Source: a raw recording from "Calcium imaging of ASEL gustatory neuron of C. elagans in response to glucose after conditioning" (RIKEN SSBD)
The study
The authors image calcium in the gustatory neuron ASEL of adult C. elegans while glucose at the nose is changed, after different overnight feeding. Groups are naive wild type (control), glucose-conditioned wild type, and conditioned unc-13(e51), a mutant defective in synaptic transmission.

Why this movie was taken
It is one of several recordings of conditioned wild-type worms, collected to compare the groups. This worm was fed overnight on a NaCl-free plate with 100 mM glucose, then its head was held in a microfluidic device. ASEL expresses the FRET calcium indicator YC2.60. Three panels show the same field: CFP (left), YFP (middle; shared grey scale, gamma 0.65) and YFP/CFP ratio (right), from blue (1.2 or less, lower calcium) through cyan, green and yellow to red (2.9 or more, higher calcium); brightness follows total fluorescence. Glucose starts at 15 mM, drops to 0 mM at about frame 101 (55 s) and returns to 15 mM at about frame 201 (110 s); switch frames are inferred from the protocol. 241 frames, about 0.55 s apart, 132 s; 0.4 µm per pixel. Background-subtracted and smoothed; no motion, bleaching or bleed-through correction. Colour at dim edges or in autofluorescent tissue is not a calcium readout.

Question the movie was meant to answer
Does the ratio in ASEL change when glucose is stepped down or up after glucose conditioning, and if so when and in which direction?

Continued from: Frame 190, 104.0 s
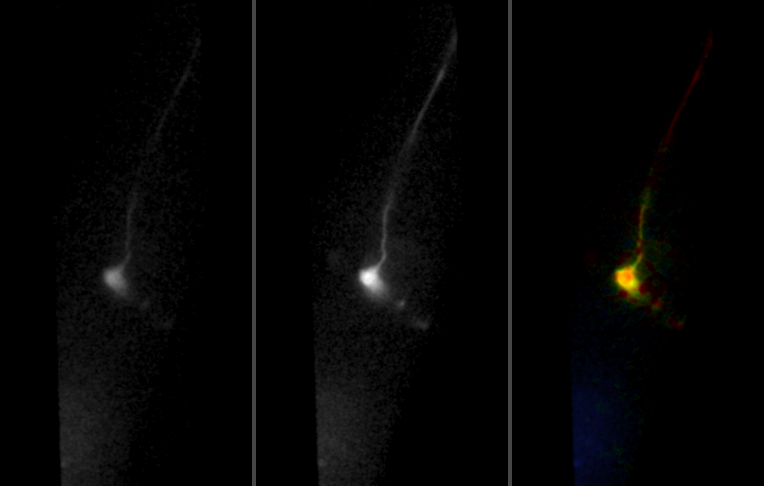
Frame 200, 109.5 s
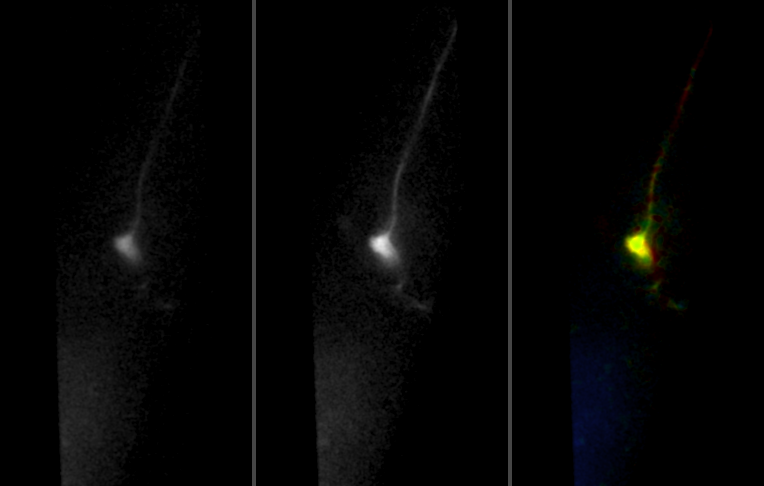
ASEL's calcium probably eases from its plateau about 51 s after the inferred glucose removal, shortly before glucose is due back. The cell-body ratio stays near 2.65 through 105.6 s, then slips to about 2.45, mostly by 107.8 s. The nearby dendrite and axon shift slightly downward, but YFP dims without CFP brightening in return, so part of the change may be defocus rather than YC2.60 releasing calcium.

If the easing is real, clearance is slightly overtaking entry as channels inactivate, the sensory response adapts, or a burst of depolarizations pauses. The switch time is inferred, so early arrival of glucose remains possible, but this fall cannot yet be credited to its return.

The cell body slides noseward throughout. A few seconds earlier, noseward movement accompanied a higher ratio, so that optical pattern does not readily explain this fall. Calcium still far exceeds its pre-step level, and a dip this small does not yet show that the plateau is ending.

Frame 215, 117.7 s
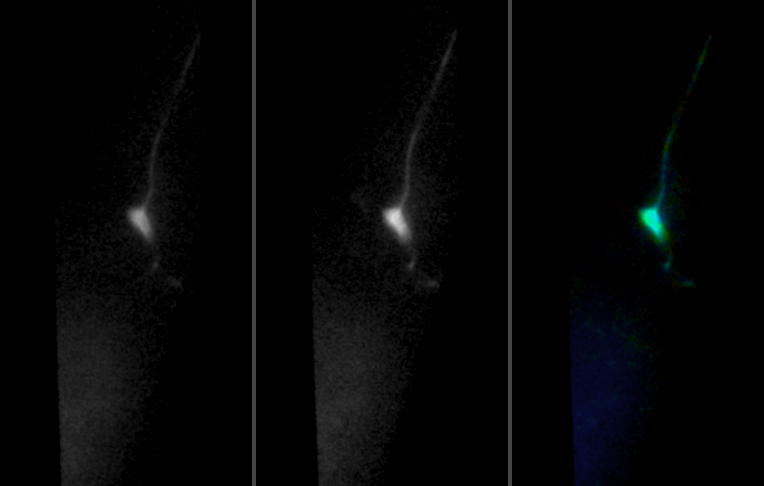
ASEL's calcium falls from its plateau to the lower part of its range within about 8 s of the inferred glucose return, ending the raised state that lasted most of the glucose-free period. The cell-body ratio first recovers briefly to about 2.55 at 110.0 s, then drops fastest between about 110.6 and 113.3 s and more slowly to about 1.74, near its pre-step level, by 117.7 s. CFP brightens and YFP dims while the dendrite and axon also shift downward, as expected if YC2.60 is releasing calcium throughout the neuron.

Most of the noseward slide is over by 112.2 s, yet the ratio keeps falling with the cell body nearly still, so movement poorly explains the fall.

Returning glucose probably reduces depolarization and closes calcium channels, letting pumps and exchangers dominate; the fall slows in much the same way as the decline that opened the recording, so clearance and YC2.60's slow release may set its pace. The 109.5 s easing had partly reversed, so the lasting fall starts at about the expected switch. Together with the earlier rise, this favours ASEL being excited by glucose removal and quieted by its return, although spontaneous termination of the plateau remains possible in a single trial.

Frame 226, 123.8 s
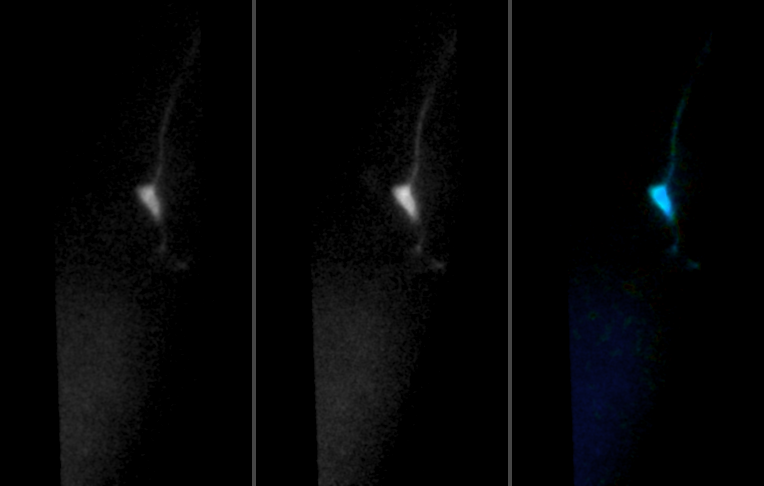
ASEL keeps lowering its calcium through about 14 s after the inferred glucose return, with no rebound and no rise to the upward step. The cell-body ratio declines smoothly from about 1.74 to 1.54, toward the low end of its scale, and more slowly than in the seconds just after the switch. CFP brightens as YFP dims slightly, and the axon shifts down too, as expected if YC2.60 is still releasing calcium.

Pumps and exchangers are probably finishing clearance with little calcium entry left, and the indicator's slow release lengthens the tail. The 117.7 s level was therefore not the endpoint I implied. ASEL is now below the level it held just before the step-down, but that level followed two spontaneous rises, and the ratio was lower still at 14 to 28 s in 15 mM glucose. This looks like a return to its quiet state rather than an undershoot.

Much of the fall precedes the noseward slide, which is fastest between 121.5 and 122.7 s, so movement is a poor explanation. The forward part of the dendrite fades during that slide, probably through tilt out of focus.

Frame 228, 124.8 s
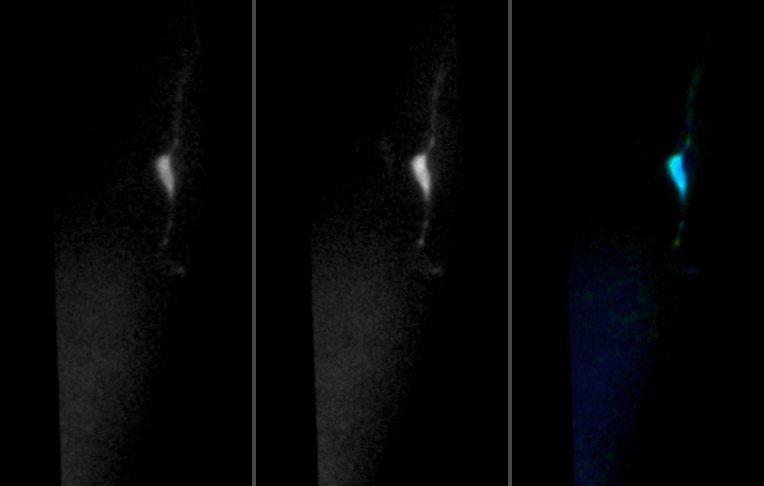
ASEL's calcium stays low about 14 to 15 s after the inferred glucose return, with no convincing response to the upward step. The cell-body ratio rises slightly at 124.3 s and remains a little higher at 124.8 s, still in the lower part of its scale. This rise coincides with a quick noseward stroke, fastest in the first half second, and the higher values sit along one side of the cell body, so most of it is probably channel misalignment. A small calcium entry remains possible, but two moving frames cannot establish it; the smooth decline has at least paused.

Body-wall muscles probably drive the stroke. The cell body narrows and the dendrite fades toward the nose, probably as the head rotates or tilts. The bend in the presumed axon barely moves, so the stretch between it and the cell body extends and straightens, probably by taking up slack. The high-ratio spot at that bend is too dim to count as a calcium signal.

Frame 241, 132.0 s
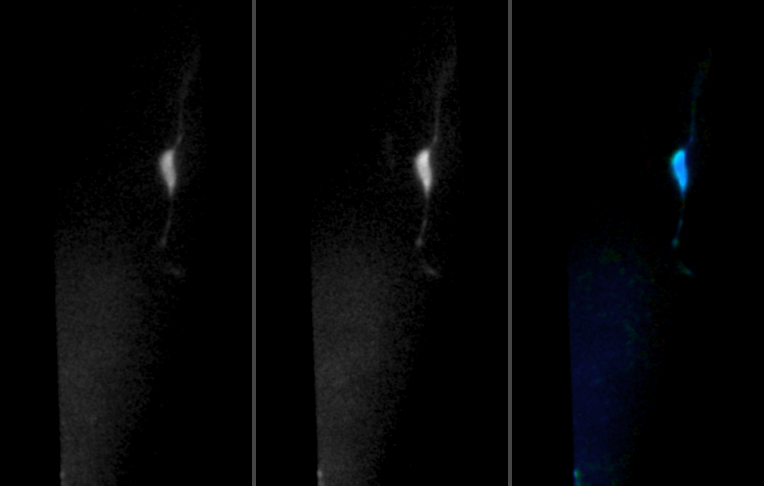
ASEL keeps lowering its calcium to the end of the recording, about 22 s after the inferred glucose return, with no transient or rebound. The cell-body ratio slips further into the low part of its scale, to about 1.5, mostly by 128.7 s, then changes little. CFP brightens while YFP does not dim, so bleaching of YFP does not explain the decline. Pumps and exchangers are probably finishing clearance with calcium channels largely closed. The small rise at 124.3 to 124.8 s did not build, and the high-ratio spot at the axon bend is gone by 126.0 s, so both were probably motion artefacts.

The cell body hardly moves after about 125 s, so movement does not explain the low level. It lies below the level just before the step-down but slightly above the quiet level of about 1.4 at 14 to 28 s in the same glucose, so it is a return to rest and gives no sign of active suppression.

In this conditioned worm, ASEL's calcium rises when glucose is removed, stays high, and falls when it returns. Spontaneous transients mean one trial cannot prove causation; comparison with naive and unc-13 worms is needed.

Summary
ASEL senses chemicals through a cilium at the nose tip, which lies outside the imaged field. Depolarization probably opens voltage-gated calcium channels, pumps and exchangers clear the calcium, and YC2.60 reports the balance. At 15 mM glucose, ASEL started high (ratio about 2.7) and decayed smoothly to about 1.4 by 14 s; part of that drop may be optical. Two rises followed without a programmed change (from about 28.6 s to 1.76, and from about 44 s to 2.05). Neither cleared fully, so the level crept up to about 1.8 before the step.

At the inferred step to 0 mM (55 s), calcium jumped within one frame interval to a peak at 55.6 s (2.6), partly recovered by 61.6 s (2.0), then climbed again between 64.4 and 66.6 s (2.7). It stayed raised, with small fluctuations, until about 105.6 s. It eased at 106–109 s, partly recovered at 110.0 s, then fell fastest at about 110.6–113.3 s, just after glucose return (110 s). It was low by 123.8 s, with no rebound by 132 s. The cell body slid repeatedly as the head moved, but the main ratio changes did not consistently follow these strokes.

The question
Yes for this worm, with limits on cause. The ASEL ratio jumps up at the glucose step-down (55.0–55.6 s), rises again at 64.4–66.6 s, and stays high for most of the glucose-free period (85.8 and 104.0 s). It falls after the step-up (mainly 110.6–117.7 s) and ends low (132.0 s). No rise to the step-up was seen. This pattern suggests excitation by glucose removal and quieting by its return. A slow creep from 53.4 s and a small dip at 106–109 s precede the switches, and earlier rises occurred without a step, but the abrupt changes match the switch times. In five other recordings of the set (two naive, one unc-13, two conditioned) the ratio also jumps at about 55 s and falls after about 110 s, so a repeatable effect of the switch is more likely than chance. Those examples also show that the basic response needs neither conditioning nor unc-13-dependent transmission. Flow or osmotic effects are uncontrolled, and what conditioning changes in size or shape cannot be judged from so few worms.

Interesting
1. ASEL responded in two stages, with a brief peak and then a lasting rise to a slightly higher level. The second could come from channel amplification, calcium stores, or synaptic or peptide input; the one unc-13 worm checked held a steady plateau, which makes classical synaptic input less necessary. I am confident in the shape but unsure of the cause. Compare repeated steps in conditioned wild type, unc-13 and unc-31 (peptide release), with cilium imaging.

2. Two rises occurred at nominally constant glucose, each decaying only partly, so ASEL met the step from a shifting level. They could be intrinsic activity, network input or movement-linked input. The events are probably real, but their source is unknown. Record long unswitched trials with a flow dye, paralysed worms, a calcium-insensitive reporter and unc-13.

3. ASEL ended below its level just before step-down (compare 52.8 and 132.0 s) but about where it sat at 14–28 s. This fits a return to its quiet state, without needing suppression by glucose. The initial high state at 15 mM and the fall after glucose return decayed with similar time constants, near 5 s, which may reflect clearance or indicator release. Test with repeated steps, sham switches and osmotically matched sorbitol.

